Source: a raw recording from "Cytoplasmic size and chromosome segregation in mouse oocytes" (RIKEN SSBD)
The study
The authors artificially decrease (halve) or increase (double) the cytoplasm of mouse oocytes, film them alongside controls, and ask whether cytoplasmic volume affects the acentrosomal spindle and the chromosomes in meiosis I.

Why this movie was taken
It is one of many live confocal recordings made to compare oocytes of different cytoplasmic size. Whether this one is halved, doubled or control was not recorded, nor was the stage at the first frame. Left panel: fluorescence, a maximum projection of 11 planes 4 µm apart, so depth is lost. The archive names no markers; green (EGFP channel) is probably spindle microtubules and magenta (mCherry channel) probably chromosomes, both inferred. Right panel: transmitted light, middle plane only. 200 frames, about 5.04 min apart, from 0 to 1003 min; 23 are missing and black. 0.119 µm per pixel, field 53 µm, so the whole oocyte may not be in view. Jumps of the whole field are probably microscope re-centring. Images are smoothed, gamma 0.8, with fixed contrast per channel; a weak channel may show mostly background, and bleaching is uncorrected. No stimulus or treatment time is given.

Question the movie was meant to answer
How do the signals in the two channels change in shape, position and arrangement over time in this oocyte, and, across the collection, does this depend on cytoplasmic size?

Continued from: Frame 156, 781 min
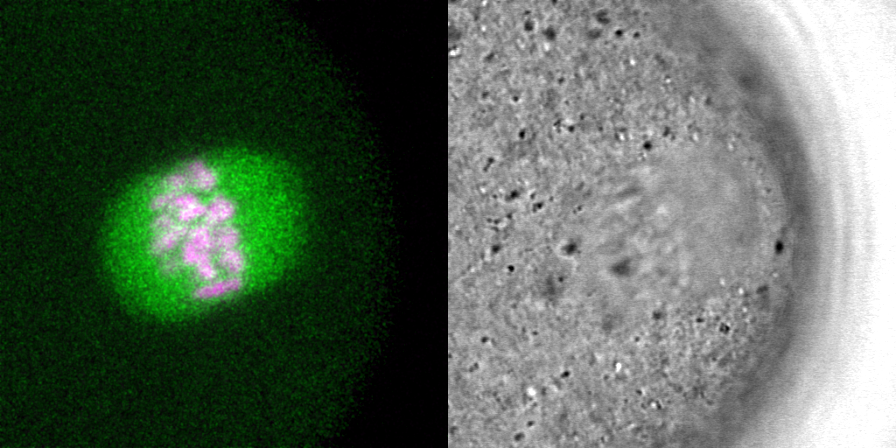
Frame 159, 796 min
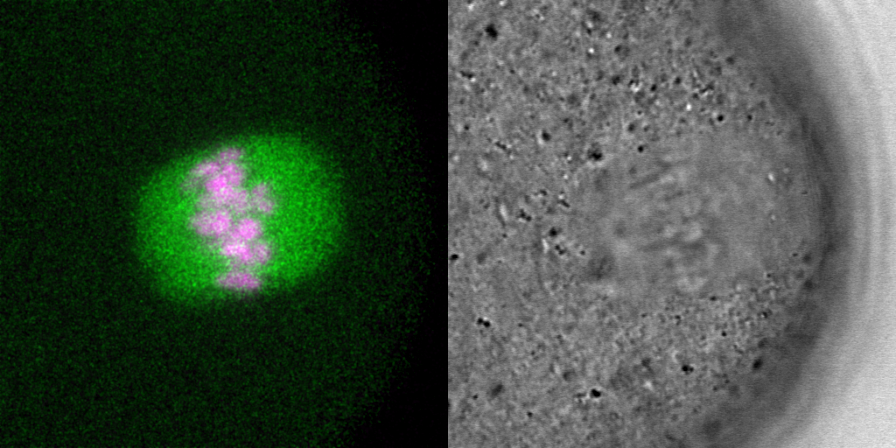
The oocyte remains in metaphase I, and its belt draws partly back together instead of splitting. The bivalents that lay along both faces of a roughly 10 µm band at 781 min are still spread at 786 min. By 796 min they are mostly within 7–8 µm and overlap more. The strong spread therefore was not the start of anaphase. Oscillating kinetochores or a slight roll of the disc could explain it, as in earlier cycles. A few bodies still stand out from the belt on either face, so alignment remains loose.

The rod-like bivalent at the belt's edge shortens slightly, to about 5 µm, and pivots by roughly 20° by 796 min, while the belt's slant barely changes. This suggests local movement of that bivalent rather than spindle rotation. Central bivalents still form streaks along the axis in transmitted light, fitting continued tension.

The spindle stays about 25 by 20 µm. Spindle and cortex shift together in the field, leaving the distance between them essentially unchanged, so migration is still not evident.

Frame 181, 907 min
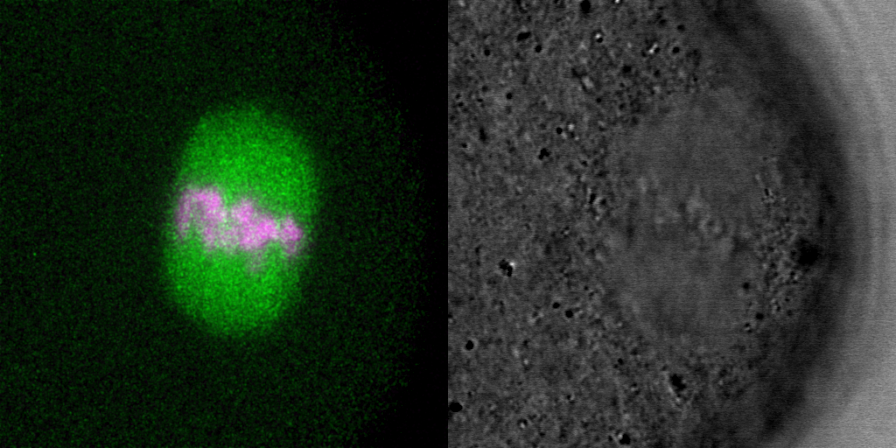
The oocyte is still in metaphase I more than 14 h after envelope breakdown. Its spindle has made its largest sustained turn of recent hours, ending nearly parallel to the nearby cortex. Belt and axis swing together by roughly 60–65°, about half of that by 832 min and most of the rest after 852 min, which indicates rotation of an intact spindle. The spindle centre gets no closer to the cortex and granular cytoplasm still lies between them, so turning again occurs without migration. Weak actin-based anchoring remains a plausible explanation.

The spindle also slims and lengthens to about 27–28 by 17–18 µm, with large clear zones at both broad poles, while the belt tightens after 852 min. As before, the disc turning edge-on explains this most simply, though real elongation and better alignment may contribute.

Tension on single bivalents is marked. At the belt edge away from the cortex, a straight rod about 7–8 µm long lies along the axis at 827–857 min, probably one strongly stretched bivalent, though two overlapping ones cannot be excluded. A second rod projects about 3–4 µm from the belt at 872–887 min and is mostly back by 907 min, suggesting continuing kinetochore movements. Homologues have not separated into two sets, so the long delay continues; its cause is unresolved.

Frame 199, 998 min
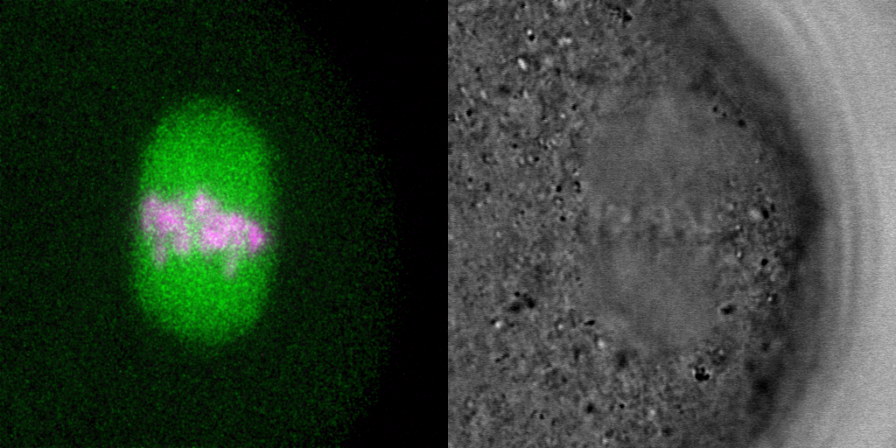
The oocyte is still held in metaphase I nearly 16 h after envelope breakdown, with no homologue separation. Its spindle has become steadier: the axis wobbles slightly until 937 min, then stays nearly parallel to the nearby cortex. The spindle is now a straight-sided barrel of about 28–29 by 17 µm. It is 1–2 µm longer than at 907 min, with width hardly changed, so this is slight lengthening, or a flatter view, rather than further slimming. Its centre keeps its distance from the cortex, so the spindle is not migrating.

The belt keeps a similar uneven outline. A rod projects about 3–4 µm from it toward one pole at 922 min and recurs through 998 min; by 993 min a second rod projects on the same side, near the belt's other edge. The earlier retraction was therefore not lasting; these bivalents are probably stretched or imperfectly aligned. Persistent checkpoint signalling could hold APC/C in check, but imaging damage or incompetence for anaphase would look the same. In one published culture, more than a fifth of mouse control oocytes had no polar body even 20 h after breakdown (PMC4418673), so such a delay needs no special cause.

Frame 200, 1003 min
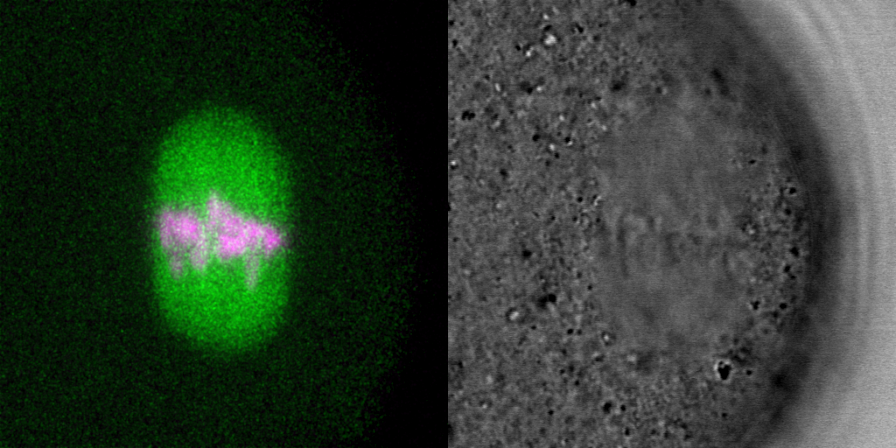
The oocyte ends the recording still in metaphase I, nearly 16 h after envelope breakdown, with no homologue separation or polar body in view. Its spindle keeps its axis and barrel shape, about 28–29 by 17 µm. Spindle and cortex shift together in the field, so this is not migration.

The bivalents stay in an uneven belt. The rod nearer the cortex reaches about 4 µm from the belt, slightly farther than at 998 min; the other rod on the same side persists, and one body peaks by about 2 µm toward the opposite pole. Such stretching fits bipolar pulling on joined homologues, but five minutes cannot distinguish it from ordinary oscillation.

Across the movie, bipolarity, alignment and tension arose without anaphase. Persistent checkpoint signalling, imaging damage or incompetence could explain this, although two other oocytes of the collection, imaged at nearly the same interval, did divide. The two nuclei suggest an enlarged oocyte. The followed spindle appears to carry one nucleus's chromosomes, since about 16–20 bodies can be told apart and no second set was seen entering the field. Linking the delay to size still requires the wider collection.

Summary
This mouse oocyte resumes meiosis I, builds a spindle without centrosomes and holds its bivalents under apparent tension, but never visibly separates homologues. It begins with two intact germinal vesicles, which move apart and break down nearly together between 40 and 50 min. In the followed one, chromatin condenses into separate bodies, probably bivalents. By 76 min microtubules, probably promoted by chromatin and MTOCs, form a ball around them. The ball elongates from about 116 min, probably through motor-driven sorting, and by 267–287 min it is bipolar, with a chromosome belt and broad poles.

For the next 12 h the belt alternately narrows (about 312, 504, 549 and 630 min) and spreads while bivalents stretch along the axis, as expected if kinetochores pull joined homologues toward opposite poles. The intact spindle turns repeatedly, notably at 428–449 and 796–907 min. Its centre goes from about 25 µm from the cortex (76 min) to 15 µm (413 min) and back to about 21 µm (1003 min) while the cortex beside it first tightens into a lobe and then flattens, so true migration cannot be isolated. It ends as a barrel of about 28–29 by 17 µm, still in metaphase I. Checkpoint signalling, imaging damage or incompetence could explain the delay.

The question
This movie partly answers the question. The first half is clear: the probable microtubule marker goes from patches at the nuclear edges (0 min) to a ball (76 min), a bipolar spindle (287 min) and a slimmer barrel (1003 min). The probable chromosomes go from nucleolar rims to scattered bodies, then to a belt that is narrow at 549 min, broader at 766 min and uneven at 1003 min. Projection confuses tilt with spindle shortening or misalignment.

Size dependence is not answered. Two nuclei suggest fusion, but the visible arc of cortex changes its radius from about 42 to 25 and back to 41 µm, so it gives no reliable cell size, and a second genome would confound volume. Broad poles and loose alignment only resemble the authors' large-cytoplasm result. Two other oocytes of the collection separated homologues about 8 h after breakdown, so this one is late beside them; a published culture, however, had only about 60% polar bodies by 12 h and 78% by 20 h (PMC4418673).

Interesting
1. *Two nuclei, but probably one nucleus's chromosomes in this spindle.* The followed body's chromosome signal at 60 min equals that of one nucleus at 50 min, it shows about 16–20 bodies, and no second set is seen entering the field later. The other set probably formed its own spindle outside view. Whole-oocyte 3D imaging with kinetochore counts would settle this.

2. *Turning within a reshaping cell.* In the largest turns belt and outline swing together, so rotation is likely; at 771–781 min only the belt shifts. The lobe and notch beside the spindle (126–156 min) could be a neck left by fusion, but a one-nucleus oocyte also tightens its cortex near the spindle. Weak anchoring, flow or imbalanced actin forces are guesses. 3D pole tracking with actin and membrane markers, and comparison after formin-2 or myosin inhibition, would test them.

3. *Late lengthening with recurring chromosome rods.* Between 796 and 998 min the spindle lengthens from about 25 to 28 µm and narrows from about 19 to 17 µm, mostly narrowing before 890 min, while rods project from the belt. This could reflect spindle remodelling during a long delay and uneven kinetochore pulling, or partly a flatter view. I am moderately sure of the change and unsure of its cause. Isotropic 3D imaging, kinetochore and Mad2 markers, checkpoint inhibition with reversine and low-light controls could separate tilt, attachment defects, checkpoint delay and photodamage.

